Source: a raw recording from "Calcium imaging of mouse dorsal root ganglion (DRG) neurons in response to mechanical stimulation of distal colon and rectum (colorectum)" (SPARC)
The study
The authors keep mouse dorsal root ganglia (DRG) connected to the colorectum ex vivo, in warm Krebs solution, and image whole ganglia while the colorectum is distended, sheared by fluid flow or perfused with chemicals. The collection was made to characterise colorectal afferents' sensitivity to osmotic and inflammatory stimuli and locate them in thoracolumbar and lumbosacral DRG.

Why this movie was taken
It is one of many recordings, not chosen for what it shows, and may be uneventful. T13 DRG of a female mouse, 16.7 weeks, saline group. VGLUT2 sensory neurons express GCaMP6f (brighter when calcium rises); only a small share of a ganglion's neurons serve the colon. The stimulus, read from the file name, is probably graded distension (15 to 60 mmHg); onset times are not recorded. Top: widefield fluorescence, reduced in size. Bottom: same field, aligned, each spot's rise over baseline relative to its surroundings (black none, white 4%), lightly smoothed. It hides field-wide changes; focus shifts, movement or debris can light it up, and rings or crescents are probably dust. 175 frames, listed as 0 to 34.8 s (about 0.2 s apart), one kept in 12, so brief events can be missed. The record's frame rate and pixel size do not fit this file; scale unknown.

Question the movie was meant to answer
Do any neurons in this ganglion change calcium during the recording, and if so, where and when?

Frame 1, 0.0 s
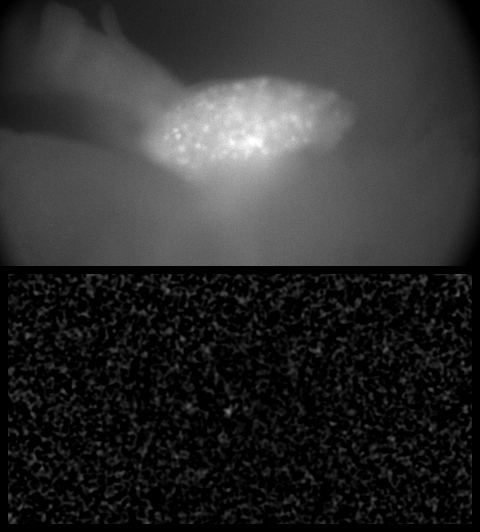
The T13 dorsal root ganglion houses the cell bodies of sensory neurons whose axons run out to peripheral tissue, a small share of them to the colorectum, and centrally toward the spinal cord. It appears as a spindle packed with rounded somata, continuous at one end with a paler trunk that is probably nerve or root. When the gut wall stretches, mechanically gated channels in colorectal endings can depolarise them and trigger spikes. Spikes that invade the soma open voltage-gated calcium channels, and GCaMP6f in these VGLUT2 neurons brightens. The probable stimulus, distension from 15 to 60 mmHg, would test which neurons respond and at what pressure, since thresholds differ among afferents.

At this moment the ganglion looks mostly quiet. The somata differ in steady brightness, with a few vivid cells near the trunk end and a bright cluster along the mid-lower margin, but this may reflect GCaMP expression, resting calcium or depth, so it does not mark firing. The rise-over-baseline map is nearly all noise, equally grainy outside the ganglion. One faint spot beside the bright cluster, and a weaker one toward the trunk end, fall within the ganglion; they could be small calcium elevations, but one frame cannot separate them from noise or slight movement.

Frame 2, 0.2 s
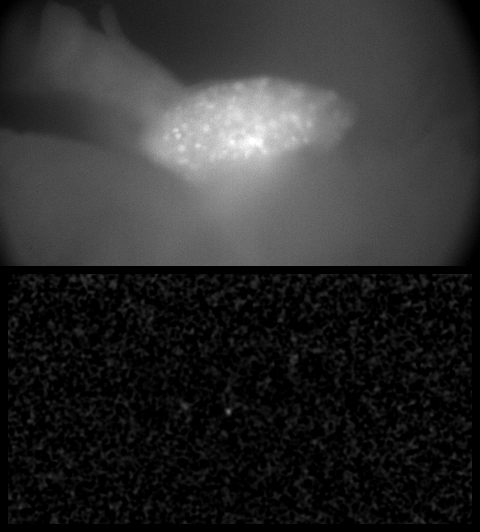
No neuron newly switches on in this interval, and the ganglion as a whole stays quiet. The two faint spots in the rise-over-baseline map hold their positions while the surrounding grain fades. The compact one, at the trunk-side edge of the bright cluster, now stands out clearly, and the weaker, more diffuse one remains near the vivid cells at the trunk end. Because they recur in the same places, random noise is a less likely explanation than my first note allowed, at least for the compact spot.

If that spot is a soma, its calcium was probably already above baseline when the recording began, either from ongoing firing or from an earlier burst still being cleared by pumps and mitochondria. In other neurons, GCaMP6f takes a few tenths of a second or longer to dim, so persistence over 0.2 s cannot tell these apart. Slight displacement or faster local bleaching could also leave a steady early excess, and nothing yet ties it to distension.

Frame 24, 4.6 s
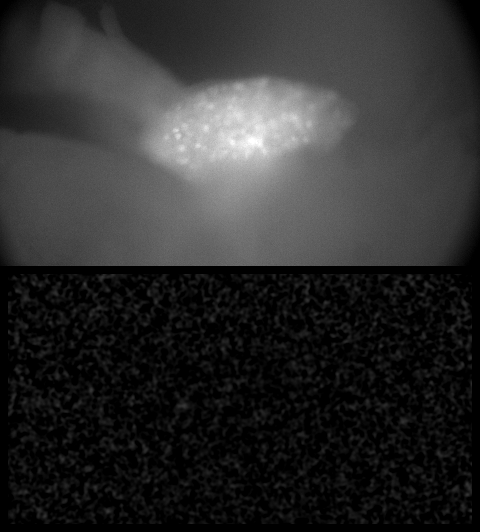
The one candidate neuron, at the trunk-side edge of the bright cluster, loses its small excess signal over this interval, and no other soma takes over. Its compact spot is weaker at 1.0 s, visible again at 1.6 s, and no longer separable from the grain from 2.4 s onward. If the signal is calcium, the cell probably fired before or around the start of recording, and its membrane pumps and mitochondria then cleared the load. Loss within about two seconds fits a small, ending transient better than sustained firing, though the uneven fading could be noise, and bleaching or slight displacement could also remove such an excess.

The diffuse spot among the vivid cells at the trunk end remains, barely above noise, at 4.6 s. With no clear rise or fall, it is weak evidence of firing; tiny movement of those bright somata could produce it. So far no neuron shows a clear onset that might mark a distension response.

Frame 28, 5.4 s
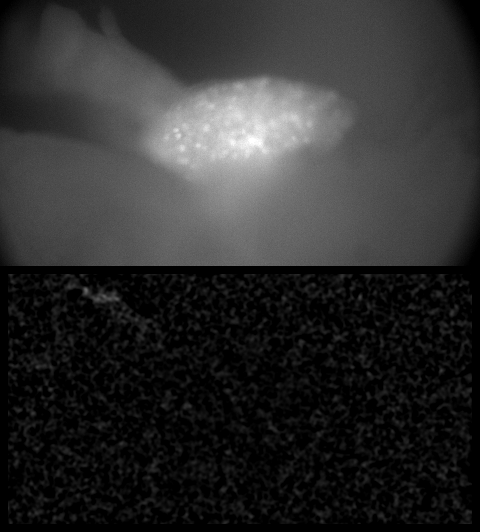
The ganglion's neurons stay quiet, and the only new signal comes from the attached nerve or root trunk. Between 5.2 and 5.4 s a streak appears along the trunk's outer margin, beside its small side stump, and fades along that edge toward the ganglion. No soma brightens with it.

The trunk probably shifted slightly. The signal follows a sharp tissue boundary rather than filling a cell or running the length of the axons, and the stump itself looks slightly displaced against the ganglion. GCaMP6f in VGLUT2 axons could brighten during a volley, but that would more likely spread along the fibres than hug one margin.

The tug could come from the gut moving as pressure changes, or from bath flow; without an onset time, it cannot be used to date distension. The diffuse spot among the vivid trunk-end cells stays at noise level, so it gains no support as firing.

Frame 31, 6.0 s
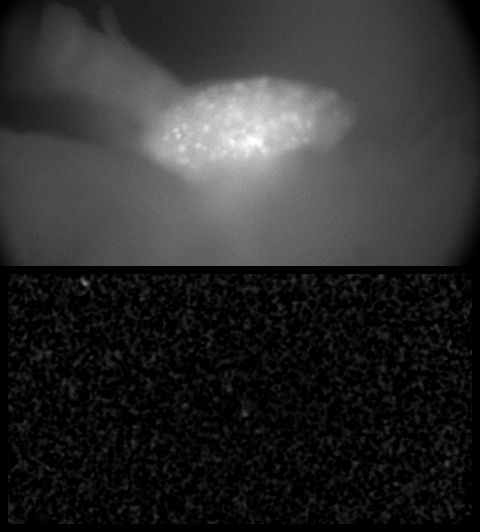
The trunk swings back while a neuron begins to load calcium. The streak along the trunk's outer margin holds through 5.6 s and is gone by 5.8 s, replaced by a small bright spot in the notch between the trunk's end and its side stump, already weaker at 6.0 s. An edge signal that vanishes within one 0.2 s step and reappears on a neighbouring edge fits tissue being tugged and rebounding. A calcium signal in axons would probably decay in place, so this strengthens the movement reading. The pull could come from gut or bath.

At 6.0 s a faint compact spot appears at the near edge of the bright cluster, just detectable at 5.8 s. It is not the early candidate: it lies two to three cell diameters further from the trunk, while the candidate's own site stays at baseline. A second neuron may therefore be starting to fire, within about half a second of the tug. Slight movement of this bright tissue could mimic it, so it would need to grow or persist while the trunk is still. An even weaker spot lies nearby, toward the ganglion's middle.

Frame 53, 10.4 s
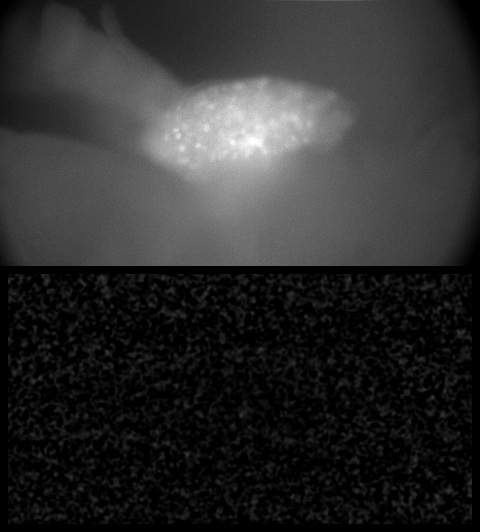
A second neuron, beside the bright cluster, goes through a calcium transient and recovers. Its faint signal at 6.0 s is distinct by 6.8 s, peaks near 7.4 s about 3% above its baseline, then fades through 8.2 and 9.0 s to near noise by 9.6-10.4 s. A compact spot that rises and decays in place, with trunk and neighbours still, makes firing much likelier than movement.

The early candidate, two to three cell diameters closer to the trunk, stays at baseline throughout. So these are two separate cells, each seen active once, not one cell firing twice.

In a similar mouse DRG preparation one action potential raised somatic GCaMP6f by more than 3%, and the signal decayed in 1-2 s (PMC6513768). A climb of about 1.5 s is too slow for one spike, so a short train is likelier, perhaps of few spikes; the uncertain frame times prevent a count.

The rise began just after the tug, and the ganglion has settled a tiny fraction of a cell diameter from its former position. A pressure step could explain both, but nothing here records pressure.

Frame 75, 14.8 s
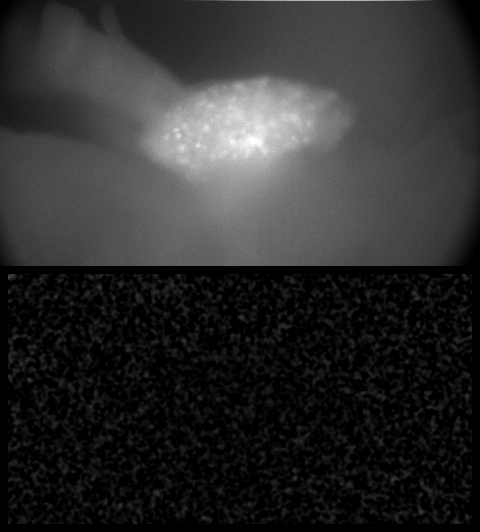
The ganglion stays quiet from 10.4 to 14.8 s. No soma clearly rises above the grain, and the trunk shows no new tug. The neuron that fired near 7.4 s is at or close to baseline; a slight flicker there near 13.6 s is no bigger than the strongest grain. Its calcium load has been cleared without clear renewed firing, which fits a brief burst better than ongoing discharge. The early candidate nearer the trunk is also at baseline.

The diffuse spot among the vivid trunk-end cells has sunk slowly to noise since the start, without a sharp rise or fall, so slow bleaching or drift explains it better than firing.

Silence does not rule out distension. T13 neurons reach the colon through the splanchnic pathway (T10-L1), where muscular stretch afferents are scarce and adapt faster than pelvic ones, and mesenteric endings often adapt rapidly (PMC6288476). A held pressure could therefore leave them quiet, or the gut may not be distended, or few visible cells serve it.

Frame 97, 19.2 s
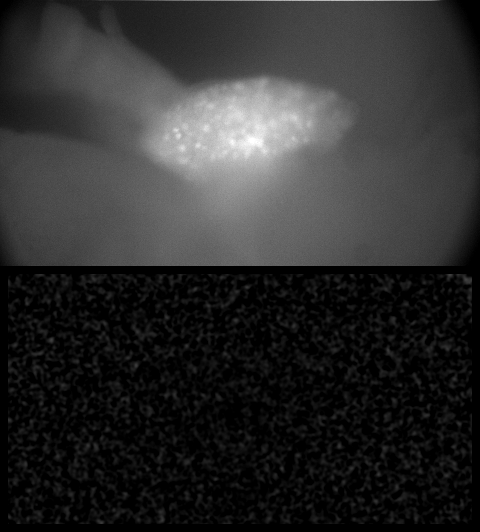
The trunk-side neuron that was the early candidate shows a small calcium rise, while every other cell stays at rest. Its spot lifts from 15.0 s, is strongest near 15.8 s at about 1% above baseline, and mostly subsides by 16.4 s. It sits at the same site as the early excess and is the strongest spot in the ganglion during that second, though single frames barely lift it above the grain. The trunk and ganglion are still, so movement is an unlikely cause.

If real, this is a small load, well below the 7.4 s transient in the neighbouring cell. In a similar DRG preparation a single spike usually raised somatic GCaMP6f by more than 3% (PMC6513768), so out-of-focus light may be diluting a spike or two here; I hold this event as probable only.

The neuron that fired near 7.4 s remains at baseline, almost 12 s after its peak, so that burst has not recurred. A uniform rise across the ganglion would be hidden in this map.

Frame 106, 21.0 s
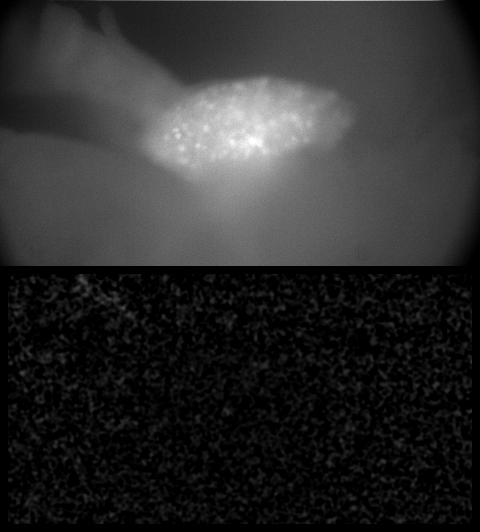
The trunk is tugged again, and just before it the trunk-side neuron shows a second small calcium rise. Its spot lifts out of the grain from about 20.0 s, reaches roughly 1% above baseline near 20.6 s and is still faintly raised at 21.0 s. It begins while the trunk is still, so the tug did not start it. It is again the strongest spot in the ganglion but close to the noise, so probable rather than certain. The neuron that fired near 7.4 s stays at baseline.

At 20.8 s a streak appears along the trunk's outer margin, and by 21.0 s it reaches up into the notch beside the side stump, with the trunk displaced sideways by a small fraction of a cell diameter. It marks the same edges as the 5.2-5.8 s event and nothing runs the length of the axons, so movement is again likelier than an axonal calcium signal. The recurrence about 15.5 s later could reflect a gut contraction, a pressure step or a change in bath flow; the movie cannot say which.

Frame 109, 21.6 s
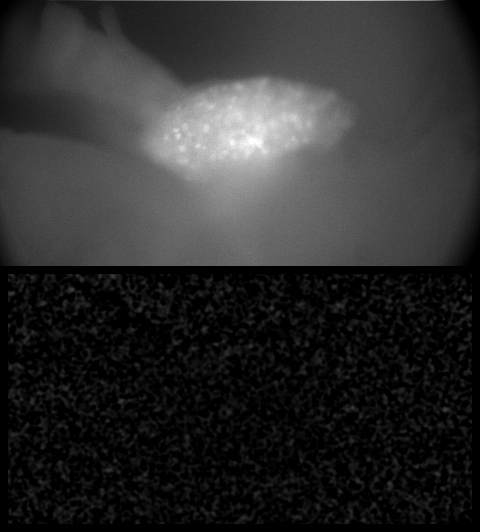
The trunk recoils from its second tug, and the trunk-side neuron keeps its small calcium excess. The streak along the trunk's outer margin gives way at 21.2 s to a small bright spot in the notch beside the side stump, which weakens at 21.4 s and is gone by 21.6 s. At 21.4 s the trunk has swung past its resting position and the outer margin drops below its surroundings. An axonal calcium rise would not flip sign along an edge within 0.2-0.4 s, so this is mechanical recoil of a tethered nerve.

At 21.2 s the whole field, tissue and empty background alike, briefly brightens by a similar absolute amount. That is stray or scattered light, not a calcium rise across the ganglion, and it hints that the bath or optics were disturbed together with the trunk. Gut motion alone would not obviously do that.

The trunk-side neuron stays slightly raised, at about 1%, through 21.6 s. The neuron that fired near 7.4 s shows nothing, so this tug did not repeat what followed the first.

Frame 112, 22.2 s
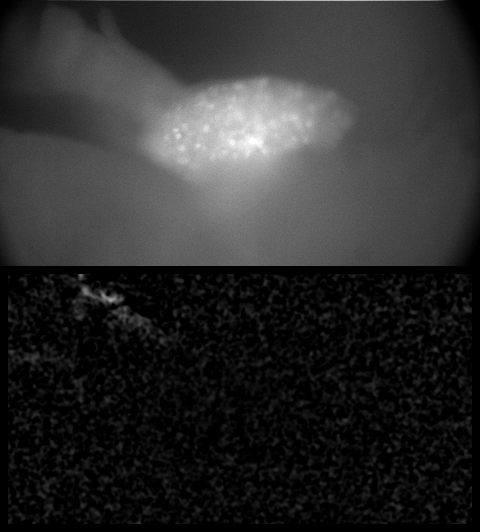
The trunk is pulled a third time, barely a second after its last recoil, while the ganglion's neurons show no new rise. A faint streak returns along the trunk's outer margin at 22.0 s, and by 22.2 s it is stronger, running from the notch beside the side stump toward the ganglion. A weak band also appears along the trunk's opposite edge, so the trunk may be tilting or changing focus as well as sliding. Signal confined to tissue borders still argues against an axonal calcium volley.

This episode therefore no longer simply repeats the single tug and rebound at 5.2-6.0 s. Repeated pulls could come from gut contractions, changing pressure or unsteady flow.

The trunk-side neuron's faint excess sags toward the grain as this pull begins, the opposite of a mechanically driven response. The neuron that fired near 7.4 s stays at baseline about 1.4 s after the 20.8 s tug, the lag at which its earlier signal was already clear. That weakens a link between tug and firing.

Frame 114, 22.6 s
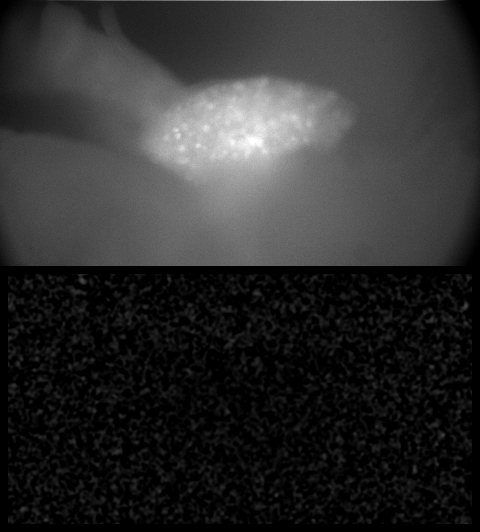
The trunk comes back from its third pull, and no neuron responds clearly. It stays fully displaced at 22.4 s, with the outer-margin streak and the faint band on the opposite edge still present, and by 22.6 s it is back at its resting position and both are gone. GCaMP6f in DRG somata takes 1-2 s to return to baseline (PMC6513768), so loss of the whole signal within one 0.2 s step fits moving tissue, not calcium clearing from axons. The trunk is still moving at 22.6 s, so whether it overshoots as before is not yet visible.

The whole field again brightens for this one frame, as it did during the previous recoil. The same disturbance probably struck bath or light path both times.

The neuron that fired near 7.4 s stays in the grain about 1.8 s after the 20.8 s tug, close to when its earlier transient peaked. A repeatable link between tug and firing in that cell now looks unlikely. The trunk-side neuron remains only faintly raised.

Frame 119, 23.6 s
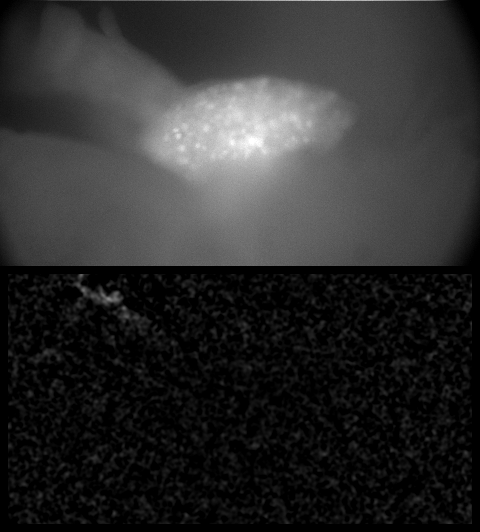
The trunk overshoots its resting position and is then pulled again, the third pull in about three seconds. At 22.8 s it has swung to the opposite side by about half the preceding pull, and it drifts back by 23.4 s with its edges dim. Within one 0.2 s step a bright streak then appears along the outer margin, from the notch beside the side stump toward the ganglion, with a faint patch on the opposite edge. This repeats the 22.0-22.4 s pattern, and the border-hugging signal again argues against an axonal volley.

Starts near 20.8, 22.0 and 23.6 s suggest a swing driven repeatedly. In isolated mouse colon, large motor complexes come about three minutes apart (PMC8934436), and a similar colon-DRG preparation was bathed in nifedipine (PMC6513768), which would suppress contractions if used here. Unsteady perfusion or pressure control are likelier causes, though this is a guess.

The neuron that fired near 7.4 s shows no rise. The trunk-side neuron stays only marginally above the grain, with no step at the new pull.

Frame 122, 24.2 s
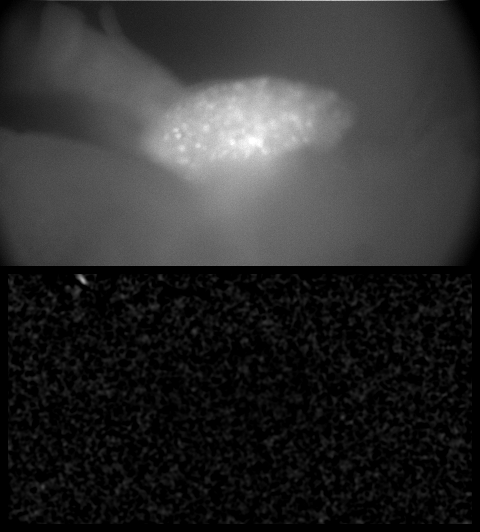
The trunk completes its latest pull and swings back, while the ganglion's neurons show no new rise. The streak along its outer margin strengthens and lengthens toward the ganglion at 23.8 s, together with the band on the opposite edge. The trunk is still almost fully displaced at 24.0 s, then returns to near rest by 24.2 s, leaving one small bright spot in the notch beside the side stump. The same spot marked the returning trunk at 5.8 and 21.2 s, as expected of an elastic, tethered nerve. Both borders rising and falling together also favours a tilt or focus change over calcium in axons.

The whole field brightens again for the frame of return, as at 21.2 and 22.6 s. A recurrent disturbance of the bath or rig would account for light and movement together.

The neuron that fired near 7.4 s stays at baseline, and the trunk-side neuron is at most faintly raised. These pulls evidently do not drive a clear calcium rise in the visible cells, either because they do not strain the sensory endings enough or because few of these neurons innervate the moving tissue.

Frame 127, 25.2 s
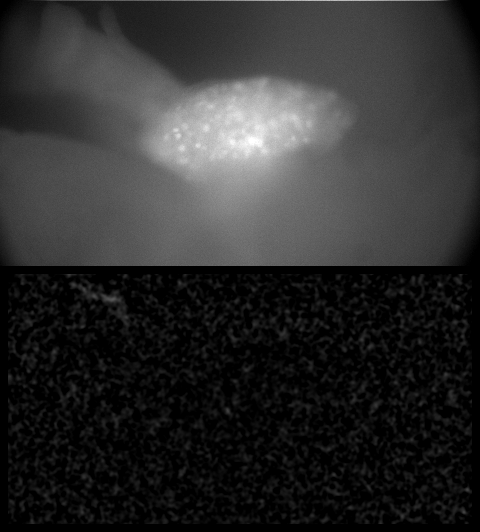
The trunk overshoots, settles slowly and then begins to be pulled again, while the trunk-side neuron starts to rise. The trunk swings past rest at 24.4 s, with the notch spot still present, and drifts back through 25.0 s. At 25.2 s a faint streak returns along the outer margin. It again follows a tissue edge, so movement remains likelier than axonal calcium.

Pulls have now started near 20.8, 22.0, 23.6 and 25.2 s, a fairly regular run. Spacing of 1.2-1.6 s would suit pulsing perfusion, pressure control or a disturbed bath better than large colonic contractions, but small local contractions remain possible.

By 24.8 s the trunk-side neuron has sunk into the grain, so its faint excess since about 20 s has ended. At 25.2 s a very faint compact spot returns there. The site is that of the early candidate, not of the cell that fired at 7.4 s, which is silent. A single frame, coinciding with a pull, cannot show firing; the spot would have to grow and persist once the trunk is still.

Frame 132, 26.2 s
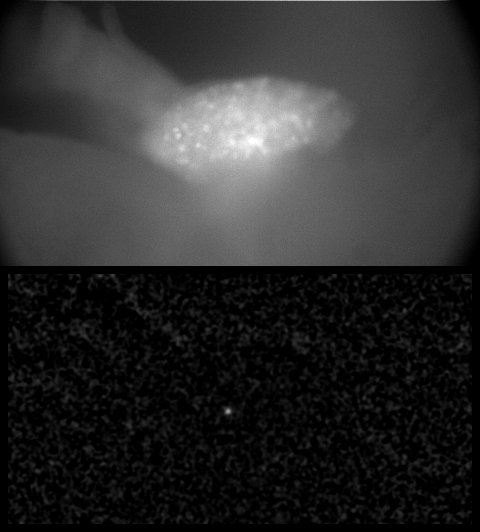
The trunk-side neuron fires, its first strong transient since the early excess. The hint at 25.2 s grows in place through 25.4 and 25.6 s, peaks around 25.8-26.0 s about 3% above baseline and is still clear, slightly dimmer, at 26.2 s. The trunk's edge signals peak at 25.4-25.6 s and are gone by 26.0 s, so the spot outlasts the pull and passes the test I set. Equally sharp-edged cells elsewhere in the ganglion do not brighten, so movement does not explain it. Calcium entering with spikes faster than the soma clears it is the likeliest cause.

This is not the neuron that fired near 7.4 s, which lies two to three cell diameters away beside the bright cluster and stays dark. So at least two neurons change calcium, at different times and not together. The trunk-side cell's climb takes about 0.6 s, against about 1.5 s in the other, suggesting a tighter burst.

Each strong rise began near a trunk pull, yet three pulls from 20.8 to 23.6 s evoked nothing clear. A pressure change could drive both tissue and neuron, or the firing could be spontaneous.

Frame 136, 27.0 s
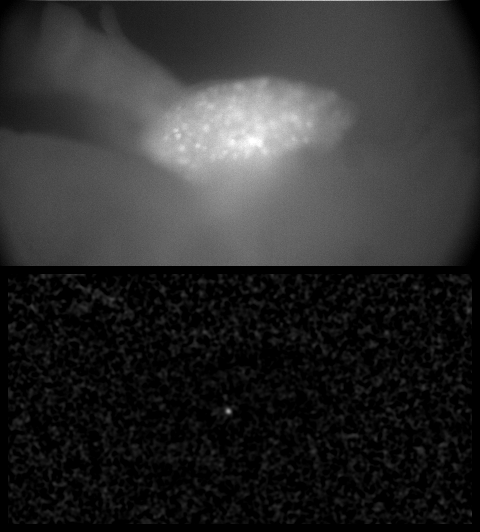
The trunk-side neuron holds its calcium high from 26.2 to 27.0 s, probably because it is still firing. Its compact spot stays in place at nearly constant brightness, so the slight dimming at 26.2 s was not the start of recovery. In a similar DRG preparation GCaMP6f falls to baseline within 1-2 s of a spike, and repeated spikes sum (PMC6513768), so a level held for about a second points to continuing spikes. Slow clearance after a larger burst could also flatten the decline, and the listed times are uncertain.

The trunk swings past rest at 26.2 s and eases back by 27.0 s, when a faint edge signal returns near the notch. The neuron's signal does not follow this swing, so movement does not explain the plateau.

Discharge that outlasts the pull would suit a colonic afferent under held pressure, but spontaneous firing remains possible without a pressure record. The neuron that fired near 7.4 s remains silent and no other soma joins in.

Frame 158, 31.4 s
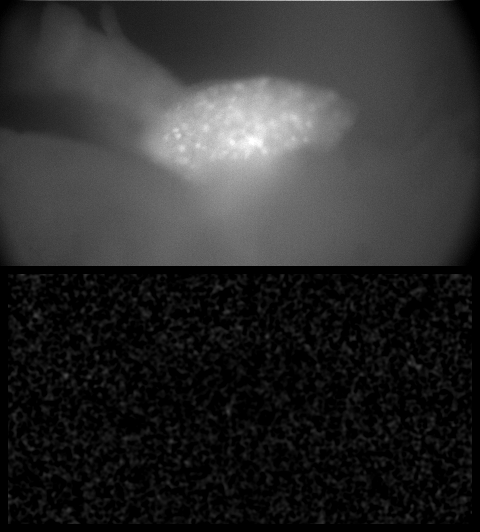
The trunk-side neuron peaks once more and then winds down without fully recovering. Its spot brightens slightly to a second maximum near 27.4 s, then weakens in place through 27.8, 28.4 and 28.8 s. The fade is uneven, with small recoveries near 29.4 and 30.2 s, and reaches about a quarter of the peak at 30.6-31.0 s. It never reaches zero: at 31.4 s the spot is still above the grain at that site. GCaMP6f in DRG somata usually clears in 1-2 s (PMC6513768), so this fade of more than 3 s, with bumps, suggests that sparse spikes continue while the main discharge slows.

The episode has therefore lasted at least 6 s since 25.2 s, far longer than the single transient of the cell beside the bright cluster. Prolonged firing would suit an afferent that adapts slowly under held pressure, or an irregular spontaneous discharger; the movie cannot choose.

A last, weaker trunk swing peaks at 27.2 s, close to the second maximum, and dies away by about 28 s. The trunk then stays still while the neuron remains raised. No other soma brightens.

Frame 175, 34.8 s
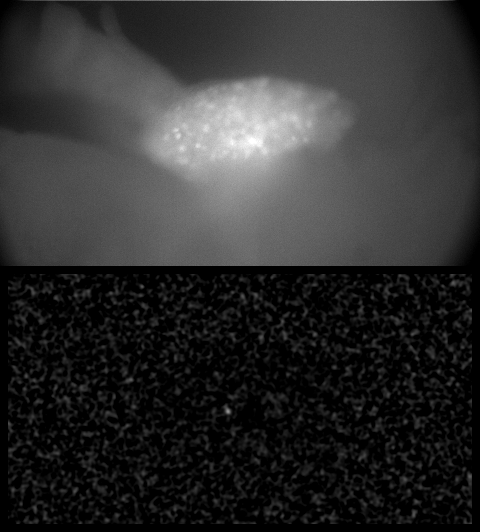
The trunk-side neuron speeds up again before it has recovered. Its calcium stays at about a third of the earlier peak through 32.8 s, is distinctly higher by 33.2 s and climbs in place to a peak near 34.4 s, as high as before. Voltage-gated calcium entry during renewed spiking is the likeliest cause. The cell is still raised at 34.8 s; grain is stronger across the whole field then, so its slight dimming cannot be read as recovery. The recording ends with this cell active.

No trunk pull is visible around this rise, so a pull is not needed for firing. From 25.2 s to the end the cell has not returned to baseline, so this is one prolonged, uneven episode with maxima near 25.8, 27.4 and 34.4 s, preceded by the fading excess at the start and two weak rises near 15.8 and 20.6 s.

The cell beside the bright cluster has stayed silent since its single transient near 7.4 s. Two neurons are therefore the movie's answer. Spontaneous discharge or a pressure response both remain possible without pressure timing or proof of colonic innervation.

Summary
The T13 ganglion holds sensory cell bodies whose axons run to peripheral tissue and the spinal cord. Spikes reaching a soma open voltage-gated calcium channels, GCaMP6f brightens, and pumps and mitochondria then clear the load. Two compact sources, probably two neurons two to three cell diameters apart, went through this at different times. One, beside the bright cluster, rose once from about 5.8 s, peaked near 7.4 s (about 3%) and recovered by about 10 s. The other, closer to the trunk, began with an excess that faded by about 3 s, showed weak rises (about 1%) near 15.8 and 20.6 s, then rose strongly from 25.2 s. It stayed above baseline to the end, with maxima near 25.8, 27.4 and 34.4 s and a low near 31 s. No other soma changed convincingly. The trunk was tugged near 5.4 s and swung repeatedly from 20.8 to about 28 s, giving edge signals that came and went too abruptly for calcium clearance.

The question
Yes: two probable neurons change calcium, both near the bright mid-lower cluster. The cell at the cluster's near edge is active at 5.8-10 s only. The trunk-side cell is active at 0-3 s and from 25.2 s to the end, with weaker, less certain rises near 15.8 and 20.6 s. Both strong signals also appear in the unprocessed fluorescence, keep their positions, and are absent from equally sharp-edged neighbours. In a shear recording of the same field neither cell responds. I read the trunk signals as movement, and four brief field-wide brightenings at 21.2-26.0 s as stray light. The cause is not clear: without pressure timing, distension cannot be separated from spontaneous firing, nor is colonic innervation shown. Small, brief, deep or field-wide responses could be missed. Listed times are uncertain; a similar preparation was filmed at 100 frames/s (PMC6513768), which would make intervals here about 0.6 as long.

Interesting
1. The two neighbouring cells behave differently: one gives a single transient, the other a prolonged, uneven episode of nearly 10 s. They could be afferents with different adaptation or threshold, or unrelated spontaneous firing. I am confident that they are separate cells, not of the cause. Synchronised pressure records, repeated distension, and lidocaine or tetrodotoxin on the peripheral nerve would locate the origin.

2. The trunk-side cell does not return to baseline after 25.2 s. Somatic GCaMP6f usually clears in 1-2 s (PMC6513768), so continuing sparse spikes are likely; slow clearance is possible. Confidence is moderate. Full-rate imaging with simultaneous single-unit or intracellular recording would test it.

3. The ganglion shifts by a tiny fraction of a cell diameter at 5.4 s, holds until about 20.5 s, and then returns during the swings, with pulls starting every 1.2-1.6 s. The first transient follows the shift at once. A pressure step or bath disturbance could cause it; the accompanying flashes favour a disturbance for the swings. Three pulls evoked nothing clear, and the last rise had no pull, so pulls alone do not explain firing. Gut video with pressure and pump records would test this.

